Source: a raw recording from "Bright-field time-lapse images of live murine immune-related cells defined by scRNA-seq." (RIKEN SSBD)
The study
The depositors filmed single live mouse cells, then isolated each with an automated cell picker and profiled it by single-cell RNA sequencing, which gave its type. One set covers three cell lines (T cell, leukemia, hematopoietic progenitor); the other covers primary blood CD4+ T, CD8+ T and B cells.

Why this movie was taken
It is one of many recordings in a collection pairing label-free movies with sequencing-defined cell types; it was not chosen for any event. It shows one cell assigned to the leukemia line, apparently imaged in a mixture of the three lines (inferred from the file name). Bright field, Nikon Ti2-E inverted microscope, 20x, one focal plane; grey levels are optical contrast and depend on focus, not a reporter. 30 frames, 1 min apart, 0 to 29 min. The 32 x 32 µm crop was enlarged 4x (0.08 µm per pixel as shown) with one fixed contrast; no frames were dropped or averaged. The crop appears re-centred on the cell in each frame (inferred), so travel across the dish cannot be read. No treatment or control is recorded; medium, temperature and substrate are unknown.

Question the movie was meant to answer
None is stated for this movie; a neutral one is how do the cell's outline, size and internal texture behave over 29 min, and do they change at all?

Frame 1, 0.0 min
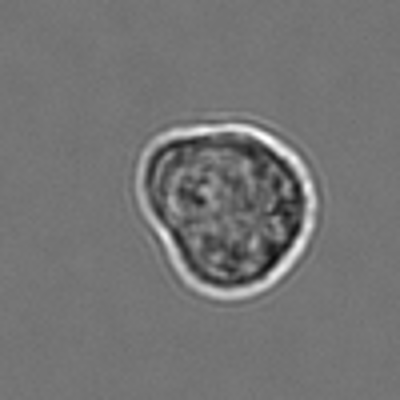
This is a single mouse leukemia-line cell, a blood cell adapted to growing unattached. In cells of this kind a large nucleus typically fills most of the volume, leaving a thin rim of cytoplasm with mitochondria, vesicles and granules. Shape reflects a balance between the contractile actin-myosin cortex beneath the membrane, which pulls the cell toward a sphere, and local actin polymerization or pressure-driven bulging, which pushes parts of it outward. Without a label, contrast comes from refractive index and focus, so no organelle can be identified with certainty. With no treatment recorded, the half hour tests only how much the cell reshapes and reorganizes by itself, before sequencing gave its type.

The cell now looks intact and is probably alive: its edge is continuous and sharply refractile, and its interior is densely textured, with no blebs, swelling or ghost-like clearing. It is about 13 µm across and not round. A flattened to slightly concave flank separates two broad lobes, so something is holding the cell away from the sphere that an evenly tense, unopposed cortex would make: slow protrusion, local contraction or weak contact with the substrate. Coarser granules gather near the flank opposite that indentation and in one lobe, while a smoother central area is probably the nucleus, with darker spots that could be nucleoli. No cleavage furrow or metaphase plate is evident.

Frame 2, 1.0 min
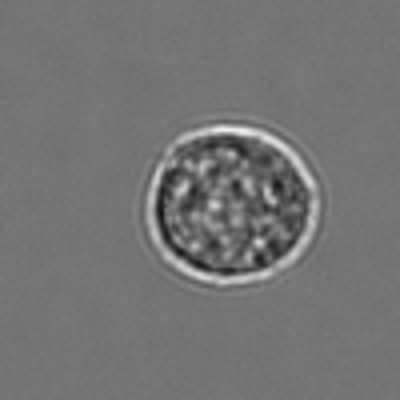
The cell has rounded up within a minute: the indented flank and the two lobes are gone, leaving a nearly circular outline about 13 µm across. The likeliest cause is that whatever held the lobes out, either local protrusion or weak contact, gave way, and cortical actin-myosin tension pulled the surface toward a sphere. T cells squeezed through a pipette take 1–2 min to relax to a round shape, or 3–5 min once activated (PMC10225623). This cell was far less deformed, so a minute is plausible for tension alone, without extra contraction. Projected area falls by about a tenth, and with thickness unseen this does not show a loss of volume.

The interior has changed just as much. Granules that were grouped near one flank are now scattered across the cell, and none can be matched with confidence, so the smooth area I called a probable nucleus is less secure. Organelles may have mixed during rounding, but the cell may equally have rolled, presenting another face or optical plane. A tracking switch to a neighbouring cell cannot be excluded. There is no blebbing or clearing to suggest death.

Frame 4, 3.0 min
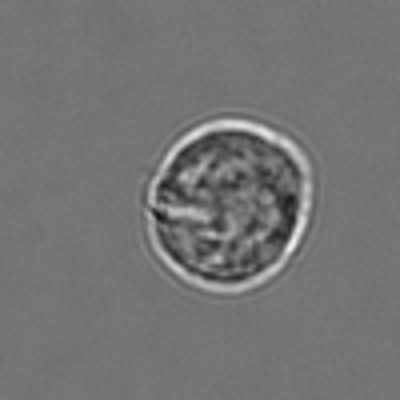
The cell finishes rounding by 2 min, keeping part of its interior pattern in place since 1 min, so it probably reshapes there without a large roll. Its surface then becomes uneven again. By 3 min a narrow notch interrupts one flank, and a bright streak runs inward from it for about 5 µm, over a third of the cell's width. The likeliest reading is a thin membrane sheet or ridge lying over or under the body and seen edge-on: in another leukemia-line cell of this collection, similar bright streaks across the body run straight out into a thin protrusion. Neutrophil-like HL-60 cells also build free-standing actin sheets under 0.75 µm thick (PMC5614560). The streak could instead be a fold where membrane and cortex pucker inward, or a nuclear cleft that happens to line up with the notch.

The notch was absent a minute earlier, so it either formed quickly or turned into view as the cell rolled. A one-sided notch with no opposing indentation gives little support for division. Diameter stays around 13 µm, without blebbing or swelling. The rounding was therefore brief rather than a settled state.

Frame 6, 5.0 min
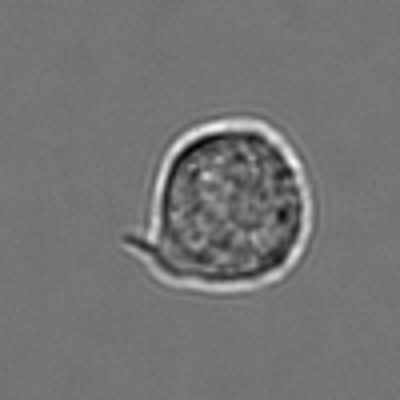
The cell is pushing out and withdrawing thin protrusions from one side. At 4 min a rounded bulge about 6 µm wide at its base extends 2–3 µm from the flank that carried the notch. It is faint, blurred and granule-free, as expected of a pressure-driven bleb or an actin-supported ruffle, thin or out of the focal plane. By 5 min it has gone. A narrow projection of similar length now juts from the lower end of that flank and runs into the cell edge, probably a membrane sheet seen edge-on, though a spike or a remnant of the bulge is possible.

The same flank stays active across three frames, suggesting a locally weakened cortex or local actin assembly, and a sheet there fits the streak at 3 min. A bright granule and part of the surrounding texture keep roughly their place between 4 and 5 min, so large rolling is unlikely in that minute and the change of protrusion is probably real. The cell body stays about 13 µm across with its granules retained, showing no sign of lysis.

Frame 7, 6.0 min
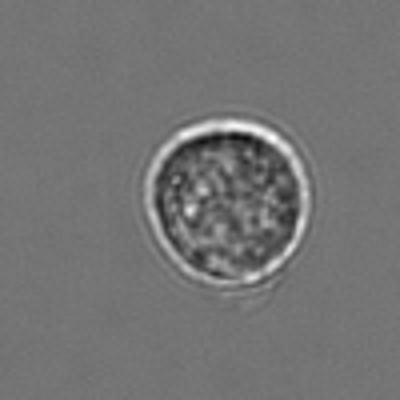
The cell has rounded up again, so its protrusions seem to come and go within a minute or so. The narrow projection on the active flank and the corner at its base are gone. The edge there is now smooth and continuous, and the body is a near circle still about 13 µm across. The cell probably took the projection back as its actin disassembled and cortical tension smoothed the surface, much as in the first minute.

Full withdrawal is not certain. Faint, blurred arcs now lie just outside a different part of the edge, about a quarter-turn away, and may be a thin ruffle or bleb out of focus. That could be a new protrusion, or the old one carried round as the cell turned. Two bright granules, possibly the pair seen at 5 min, sit roughly 3 µm from their earlier place, which fits turning or internal flow. The dense, granular interior shows no clearing that would suggest lysis.

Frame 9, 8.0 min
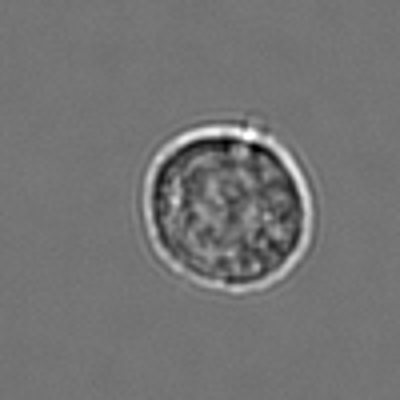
The cell makes its largest deformation since the first frame, then undoes it within a minute. At 7 min it is egg-shaped, about 15 µm long and 12.5 µm wide, with a broad blunt end near where faint arcs lay outside the edge at 6 min. Those arcs may therefore have been the start of this protrusion. Granules stay back from the blunt end behind a curved boundary, perhaps the nuclear border, leaving a smooth crescent beneath the membrane. Probably contraction elsewhere in the cortex pushed clear cytoplasm into a yielding region, although actin assembly could also drive it.

By 8 min the cell is nearly round again, about 13 µm across, so the polarity did not last. Bright granules lie near the same flank at 6, 7 and 8 min, but they sit up to about 2 µm apart between frames and the rest of the interior cannot be matched. The outline therefore really changed, but the cell may have rolled as well. A new bump about 1 µm high sits roughly opposite the vanished end, and could be a small protrusion, a vesicle or attached debris.

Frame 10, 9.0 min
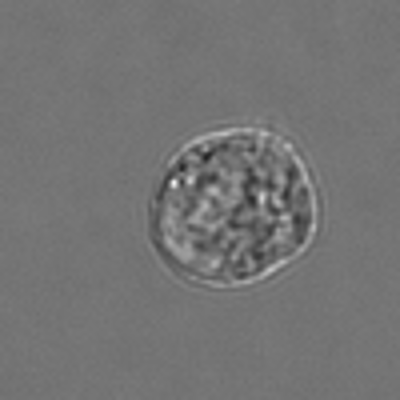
The cell is losing its roundness again, bulging on one side while the surface next to it flattens, probably because one region yields as its neighbour holds or contracts. A broad, low bulge now occupies one flank, ending in a blunt shoulder beside a flattened stretch about 5 µm long. Beneath the bulge lies a granule-poor crescent roughly 1–1.5 µm deep. This resembles the 7 min deformation in miniature, so cytoplasm is probably again being pushed into a yielding region, though actin assembly could do the same. The bulge lies about a quarter-turn from the earlier blunt end, which argues against a fixed front unless the cell turned.

Bright granules remain near the opposite flank, within about 1.5 µm of those at 8 min. If they are the same ones, the cell reshaped without a large roll. The small bump is gone or has left focus. The edge is much thinner and fainter, most likely from a focal shift, so the altered granule contrast need not mean reorganization. The body remains about 13 µm across, with a continuous boundary.

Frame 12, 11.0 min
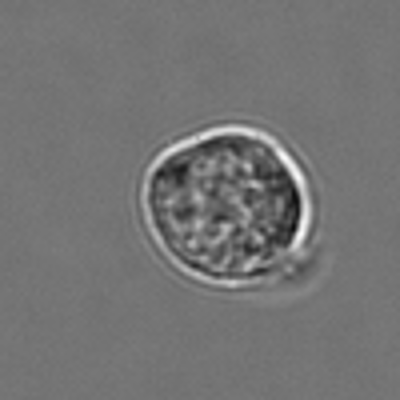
The cell is pushing out another thin protrusion, this time over two minutes from one corner. By 10 min a smooth, granule-free pocket about 5 µm long and 1.5 µm deep has opened under the membrane there. By 11 min a faint, blurred bulge extends roughly 2–3 µm beyond the body, and the sharp edge is interrupted at its base. The order, clear cytoplasm first and outward bulge next, fits a bleb inflating where cortex and membrane have loosened, but an actin-driven ruffle could look the same. In other cells a bleb typically expands for only 10–30 s (PMC4632591), so if this is one, the pocket may be a preparatory stage or a separate event. It resembles the 4 min bulge, so this seems to be a repeated behaviour.

The protrusion arises from about the stretch that was flattened at 9 min, so whatever flattened it was short-lived, unless the cell turned. The roughly opposite flank has flattened, over a dark patch 2–3 µm across, perhaps through contraction that helps drive cytoplasm across. The bright granule pair can no longer be followed, possibly because focus shifted again. The body remains about 13 µm across and densely granular, which argues against lysis.

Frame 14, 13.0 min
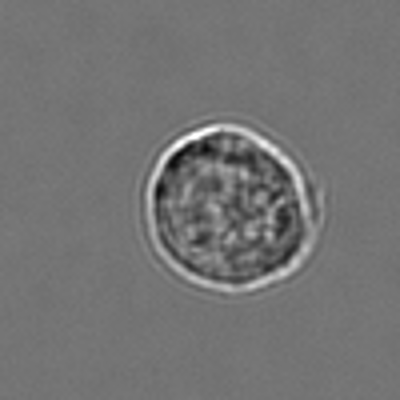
The cell takes back its bulge within a minute, and the side facing it yields next. By 12 min the edge is smooth where the bulge stood, which fits cortex rebuilding under the membrane and pulling it in, or a ruffle's actin disassembling. The roughly opposite flank, flattened at 11 min, has now rounded out over a sharply bounded, granule-poor pocket about 5 µm long and up to 2 µm deep. Withdrawal may have pushed cytoplasm across. However, a dark patch already lay under that flank before the bulge was withdrawn, so the pocket may have begun earlier, or a slight turn may have revealed it. Its dark, mottled look would also allow a vacuole or organelle cluster rather than clear cytoplasm.

This pocket does not grow into a protrusion. By 13 min it has thinned to a narrow crescent and the cell, oval at 12 min, is rounder again at about 13 µm. If it was clear cytoplasm, such a layer under the membrane does not always precede a bulge, as the 10–11 min sequence might have suggested. Instead, a faint arc about 3 µm long stands about 1 µm outside the flank next to the withdrawn bulge, probably a small new ruffle or bleb.

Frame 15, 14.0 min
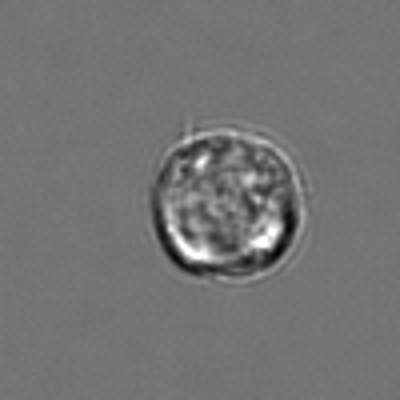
The cell no longer shows the faint arc seen at 13 min, either drawn in or lost from focus, and looks rounder, but it now carries a thin, straight projection on another part of its surface. This reaches about 2 µm outward, roughly a third of the way around from the lost arc, and joins a small bright spot at the edge. It is much narrower than the earlier bulges, so an actin-supported microspike fits better than a bleb, although a retraction fibre or a membrane sheet seen edge-on would look similar.

Over about half the edge, contrast has reversed to a broad dark rim with bright patches inside, most likely from a shift in focus or a tilt of the cell. The patches are therefore weak evidence for granules gathering there. A shallow pale crescent and a slight break in the outline on that side cannot be taken as another yielding region, and the apparent narrowing to about 12 µm does not establish shrinkage. The boundary stays largely continuous and the interior dense, arguing against lysis.

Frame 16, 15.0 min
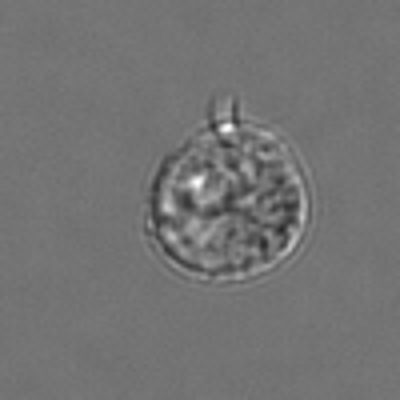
The cell now extends a broader, parallel-sided projection from near where the thin one stood. It is about 2 µm wide and reaches 2–3 µm outward, with a compact bright spot at its base. If this is the same structure, my microspike reading at 14 min is weakened. A finger-like protrusion or a ruffle seen partly edge-on, probably actin-supported, fits better, although defocus can widen a thin process into paired lines and attached material remains possible.

Its base lies about 3 µm along the edge from the earlier one. A bright granule, if the same one, moved around the cell the other way, so simple in-plane rotation does not explain the shift. The projection may be new, or the cell may have tilted. A tiny bump now sits on the adjoining flank.

The broad dark rim and bright patches seen at 14 min have mostly gone, which supports a focus or tilt effect. The body is about 12.5 µm across and still granular, without evident shrinkage or lysis.

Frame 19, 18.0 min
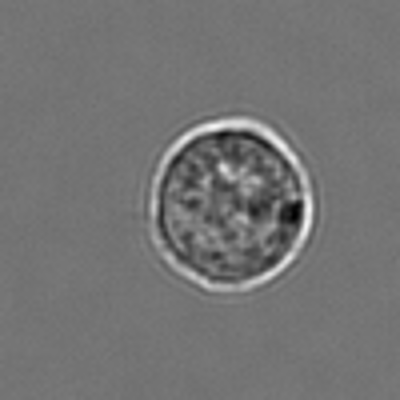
The cell withdraws its parallel-sided projection within a minute and then sends out no clear protrusion for three frames, its longest quiet spell so far. At 16 min only a blunt corner remains near the old base, as expected if the protrusion's actin disassembled and cortical tension drew the membrane back. Rolling could also have hidden it above or below the cell. At 17 min the edge fades along about a quarter of the outline, so a thin bulge out of focus could have been missed there. By 18 min the outline is sharp and near-round, about 13 µm across, with only slightly flattened stretches, which fits cortical tension that is little opposed for the moment.

A compact dark body about 1.5–2 µm wide appears against one flank at 17 min and is still there at 18 min, roughly 1 µm along. Lasting two frames, it is probably a real structure: a vacuole, a droplet, a dense granule, or a protrusion seen end-on. It may have turned into view rather than formed. The thickened rim is probably a focus effect, so it does not show a thicker cortex, and the texture remains dense without clearing.

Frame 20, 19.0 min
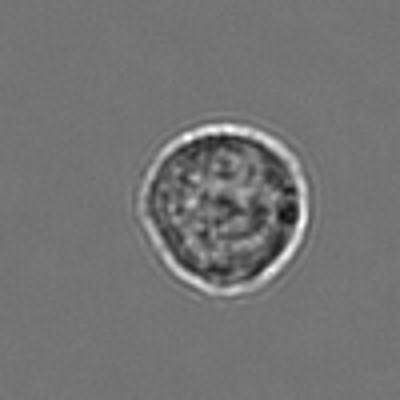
The cell goes a fourth frame without a clear protrusion, but its surface is still not evenly curved. One flank, only slightly flattened at 18 min, is now nearly straight for about 8 µm, and with a milder flattening next to it the body tapers to a blunt corner. Local cortical contraction or light contact with a surface could do this. Its width stays around 13 µm, so the change is in shape, with no evident swelling or shrinkage.

The compact dark body persists for a third frame in nearly the same place under the membrane, making a passing focus artefact less likely. A smaller dark spot now lies under 2 µm from it, having formed, split off or come into focus. The bright granules elsewhere have rearranged, so the whole cell did not simply rotate in the plane. Internal flow past an anchored body would fit, as would rolling about an axis through it. A curved line inside may be a nuclear fold, but this is a guess.

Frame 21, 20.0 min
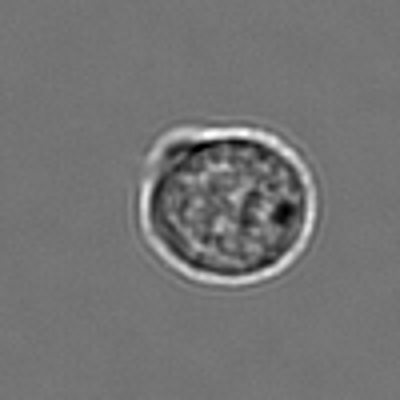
The cell ends its quiet spell by pushing out a smooth bulge about 5 µm wide and 1.5 µm high, next to the end of the flank that was straight at 19 min. A granule-poor pocket fills the bulge, and a curved boundary continuing the body's contour runs beneath it. This fits a bleb, with membrane lifted off a cortex left behind, though the boundary could be the nuclear border and an actin-driven ruffle remains possible. The outline fades at one base of the bulge, probably because membrane there is thin or out of focus.

Meanwhile the straight flank and blunt corner have rounded out, so neither contraction nor contact held them for long. The body is now oval, about 14 by 12.5 µm.

The compact dark body persists for a fourth frame but now lies clear of the edge, favouring a vacuole, droplet or granule over membrane-bound debris. Its small neighbour has gone, through merging, movement or loss of focus. The curved internal line has not kept its place, weakening my nuclear-fold guess.

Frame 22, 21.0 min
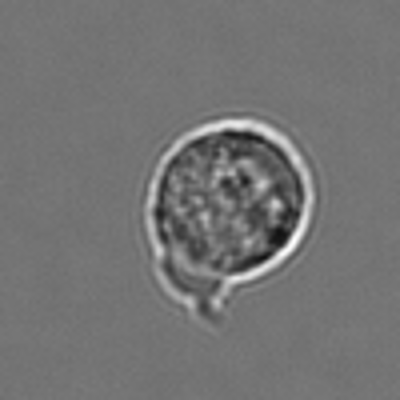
The cell retracts its 20 min bulge within a minute and makes its longest protrusion so far, about a third of the way around. A granule-free pocket about 6 µm wide at the base narrows, then ends in a fainter tail, reaching 4–5 µm in all. Granules stay behind a curved boundary that continues the body's contour, as in a bleb lifted off its cortex. The tapering tail suits a simple bleb less well; a folded actin-supported ruffle, or a bleb drawn out by contact or a membrane tether, could explain it.

A thin clear crescent already lay near this site at 20 min, so clear cytoplasm probably collected before the membrane bulged. The dark body, in its fifth frame, moved about 1.5 µm along the edge in the opposite sense, so simple in-plane turning did not carry the old bulge here. It is again against the edge, which weakens my case against membrane-bound debris. The rest of the cell stays round, about 13 µm across, and granular.

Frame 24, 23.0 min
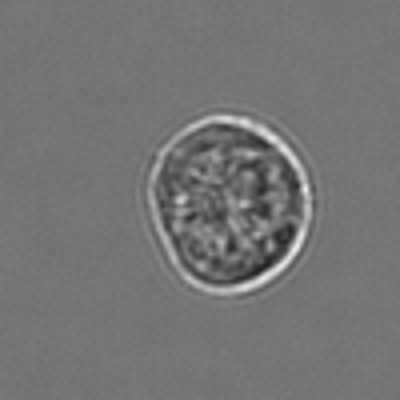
The cell takes back its longest protrusion within a minute: by 22 min pocket and tail are gone and the outline is almost circular, about 13 µm across. Part of the interior pattern keeps its place from 21 to 22 min without turning, so the protrusion was probably withdrawn rather than rolled out of view. In other blebbing cells a new cortex forms under the detached membrane and is retracted over 1–2 min (PMC4632591). This withdrawal is quicker than that, which leaves room for collapse of an actin-supported ruffle. The complete loss of the tail gives no sign of lasting adhesion.

The round state is again brief. By 23 min the cell is oval, about 14 by 12.5 µm, with a straight stretch roughly 5 µm long overlapping one end of the protrusion's former base, perhaps where rebuilt cortex is contracting harder. A thin granule-poor crescent lies under the membrane roughly opposite, without yet bulging.

The dark body cannot be followed securely through 22 min, but one near its 21 min place at 23 min has a paler centre. If it is the same structure, that slightly favours a vacuole or droplet, although focus can also create a pale centre.

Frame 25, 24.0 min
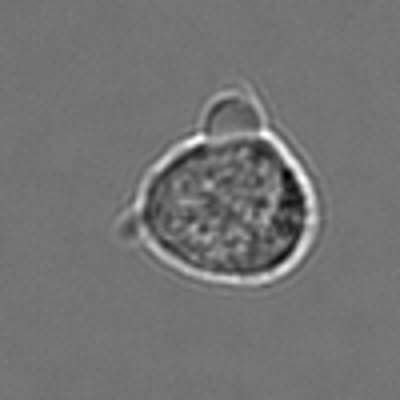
The cell inflates its clearest bleb so far, probably because contraction of the cortex raised internal pressure and lifted membrane where its attachment was weak. Within a minute a smooth dome about 5 µm wide and 3–3.5 µm high has risen near one end of the earlier long axis, overlapping the granule-poor crescent seen at 23 min. Its rim is thinner and fainter than the rest of the edge. A pale, nearly flat line crosses its base and holds the granules back, as a cortex left behind would, letting mainly clear fluid through. The straight flanks tapering to its neck fit tension around the opening. This strengthens the bleb reading for the similar 20 min bulge, though not for the tailed protrusion.

A second, blurred protrusion about 2 µm long stands roughly a third of the way around, so more than one site can yield at once. The body's long axis has shifted by about a quarter-turn, through reshaping or rolling. Several dark patches beneath one flank now prevent secure tracking of the dark body.

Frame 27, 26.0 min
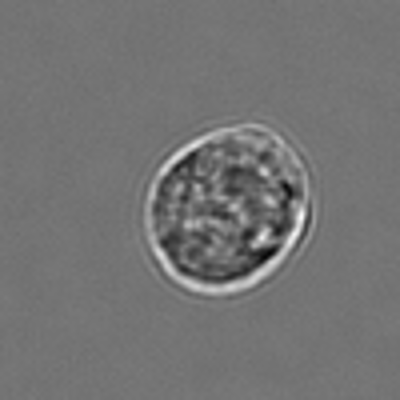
The cell retracts both protrusions within a minute, then lets another flank yield. By 25 min the clear dome is gone and the outline is nearly round, about 13 µm across, with only a shallow pale crescent near its former base. Part of the interior texture keeps its place from 24 to 25 min, so the dome was probably pulled in rather than rolled out of view. This fits actin and myosin rebuilding a cortex under the dome and pulling the membrane in, although no cortex is labelled. It is fast for that: in other cells retraction typically takes 1–2 min after 10–30 s of expansion (PMC4632591).

By 26 min a low, broad bulge spans about 8 µm of the flank beside the old bleb site. Its edge is thin and a granule-poor layer 1–1.5 µm deep lies beneath, resembling the 9 min bulge. At its lower end a faint line runs just outside the thick edge, perhaps membrane lifting from the cortex, though a ruffle or tilt could look alike.

A compact dark body lies on this flank in both frames, about 2 µm along, which argues against a large in-plane turn if it is one structure. It now sits over 1 µm inside the edge, as if the membrane moved out without it. Whether it is the earlier dark body remains uncertain. The dense interior argues against lysis.

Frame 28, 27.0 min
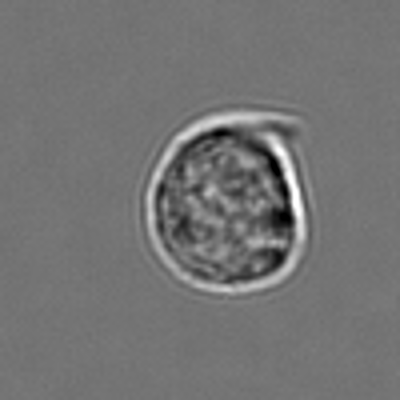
The cell pulls its broad bulge back within a minute and replaces it with a narrow, tapering protrusion at one end of the same flank. The flank, which bowed outward at 26 min, is now nearly straight for about 7 µm, with its middle drawn in by roughly 1 µm. Actin and myosin probably rebuilt the cortex there and contracted it, though the thicker edge all round points to a focus change too.

The protrusion reaches about 3 µm beyond the corner and continues the neighbouring edge almost tangentially before fading to a blurred tip. That shape suits an actin-supported ruffle seen partly edge-on better than a dome-like bleb, and recalls the projection at 5 min. Membrane gathered up as the bulge collapsed could look the same.

A bright patch near the lower end of the flank keeps roughly its place, arguing against a large in-plane turn. The dark body, if the same one, lies about 2 µm farther along and again touches the edge, as expected if the membrane came back to it.

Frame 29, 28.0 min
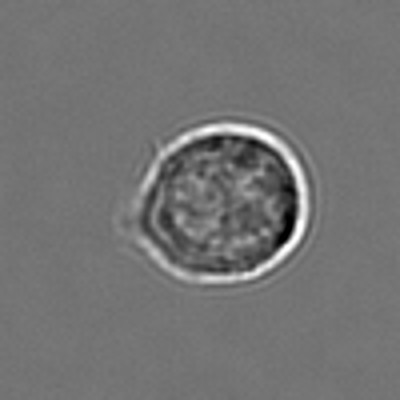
The cell draws in its tapering protrusion within a minute, and the opposite side now yields. The flank that was straight at 27 min has rounded out, so its contraction or flattening was brief, while the far side comes to a blunt corner. A granule-poor layer about 1 µm deep lies under the membrane there, bounded inside by a pale line that bends with the corner for several micrometres. The line could be cortex left behind as membrane lifts off, as at 24 min, or the nuclear border. The edge fades at the corner and faint, blurred material extends about 2 µm beyond it, probably a small bleb or ruffle out of focus. Contraction of the opposite flank may have pushed cytoplasm here, as suggested at 13 min, but timing alone cannot show that.

A dark area stays against the rounded flank near the dark body's 27 min place, arguing against a large in-plane turn. It is now longer, so the body may have merged with the dark rim or blurred into it. The cell body remains about 13 µm across and granular.

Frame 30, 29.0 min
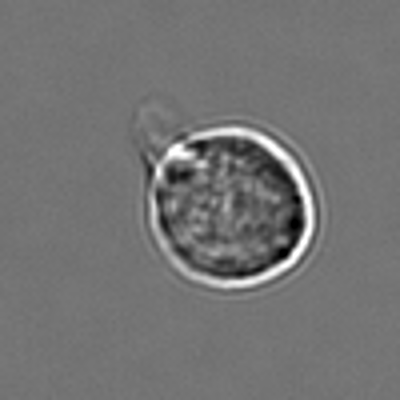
The cell smooths its blunt corner within a minute and puts out one of its longest protrusions from the adjoining flank, so its surface is still restless at the end of the recording. The new lobe is about 4 µm wide and reaches 4–5 µm outward. It is faint, blurred and granule-free, fitting a bleb or a thin actin-supported ruffle out of focus. A tiny line stood at this site at 28 min and may have been its start. The body's edge runs on across the lobe's base, with a bright patch there: perhaps cortex left behind, or overlap in depth.

The pale inner line has gone with the corner, slightly favouring transient cortex over a nuclear border. Two dark spots remain where the elongated dark area lay, so a large in-plane turn did not carry the corner to the new site.

Over 29 min the cell repeatedly reshapes but keeps a granular body about 13 µm across, without visible division or lysis. The driving mechanism remains unproven without labelled actin or myosin.

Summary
The cell behaves as a soft, granular body whose surface tends to round up but keeps yielding locally. Cortical actin-myosin tension probably does the rounding, while pressure-driven blebs or actin-supported ruffles push outward; neither is labelled. The cell lost its two-lobed shape by 1 min and was nearly round by 2 min. It then deformed repeatedly: a streak, probably an edge-on membrane sheet, at 3 min, a blurred bulge at 4 min, an egg shape at 7 min, a bulge growing over 10–11 min, and narrow projections at 14–15 min. After a quieter spell at 16–19 min, it made a low bulge at 20 min, a long tailed protrusion at 21 min and a clear dome with a second protrusion at 24 min. A tapering protrusion followed at 27 min, and a long, faint lobe remained at 29 min. Most protrusions were gone by the next frame, quicker than the 1–2 min usual for bleb retraction (PMC4632591), so none became a lasting front and some were probably missed between frames. The body stayed about 13 µm across and granular, without visible division or lysis.

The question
The movie answers the question largely for outline, less for texture. It clearly shows the outline changing: the cell is indented at 0 min, nearly round at 8 min, carries a projection at 15 min, is oval at 23 min and bears a lobe at 29 min. Projected size changes little, with a body mostly 12–14 µm across, but volume is unknown because thickness was not imaged. Internal texture stays granular while its pattern is largely replaced from frame to frame. That is not imaging noise: a round leukemia-line cell in the same collection keeps almost the same pattern and outline from one minute to the next. How much is organelle movement remains unresolved, since focus shifts (14–15 min especially), rolling or a tracking switch could contribute. In a few intervals, such as 21–22 and 24–25 min, part of the pattern stays put while a protrusion vanishes, so those withdrawals are probably real. Restlessness is not uniform in this line: of three other leukemia-line cells checked, one barely changed and two deformed strongly. That is too few to say what is typical.

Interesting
1. Granule-free protrusions sometimes rise over a line continuing the body's contour (20, 21 and 24 min). This could be cortex left behind as membrane detaches. I am moderately confident for 24 min, less for the others. Membrane and F-actin labels imaged every 1–2 s, with myosin inhibition, would test it.

2. Protrusions differ in form: a streak at 3 min, a parallel-sided projection at 15 min, a tailed one at 21 min, a dome at 24 min. The cell may use both actin-driven sheets, as HL-60 cells do (PMC5614560), and pressure-driven blebs, but defocus and viewing angle make this uncertain. Fast 3D imaging with Arp2/3 or formin inhibitors could separate them.

3. A compact dark body persists near one flank at 17–21 min, and dark spots lie on that side at 23 and 29 min. It could be a vacuole, droplet or anchored organelle. Its early persistence is fairly secure; its later identity is weak. In another leukemia-line cell a similar body lasts all 30 frames and drifts around the edge as its interior pattern turns, so such bodies can be real structures, though uneven optics are not excluded here. Lipid and lysosome dyes with focal stacks would test this.

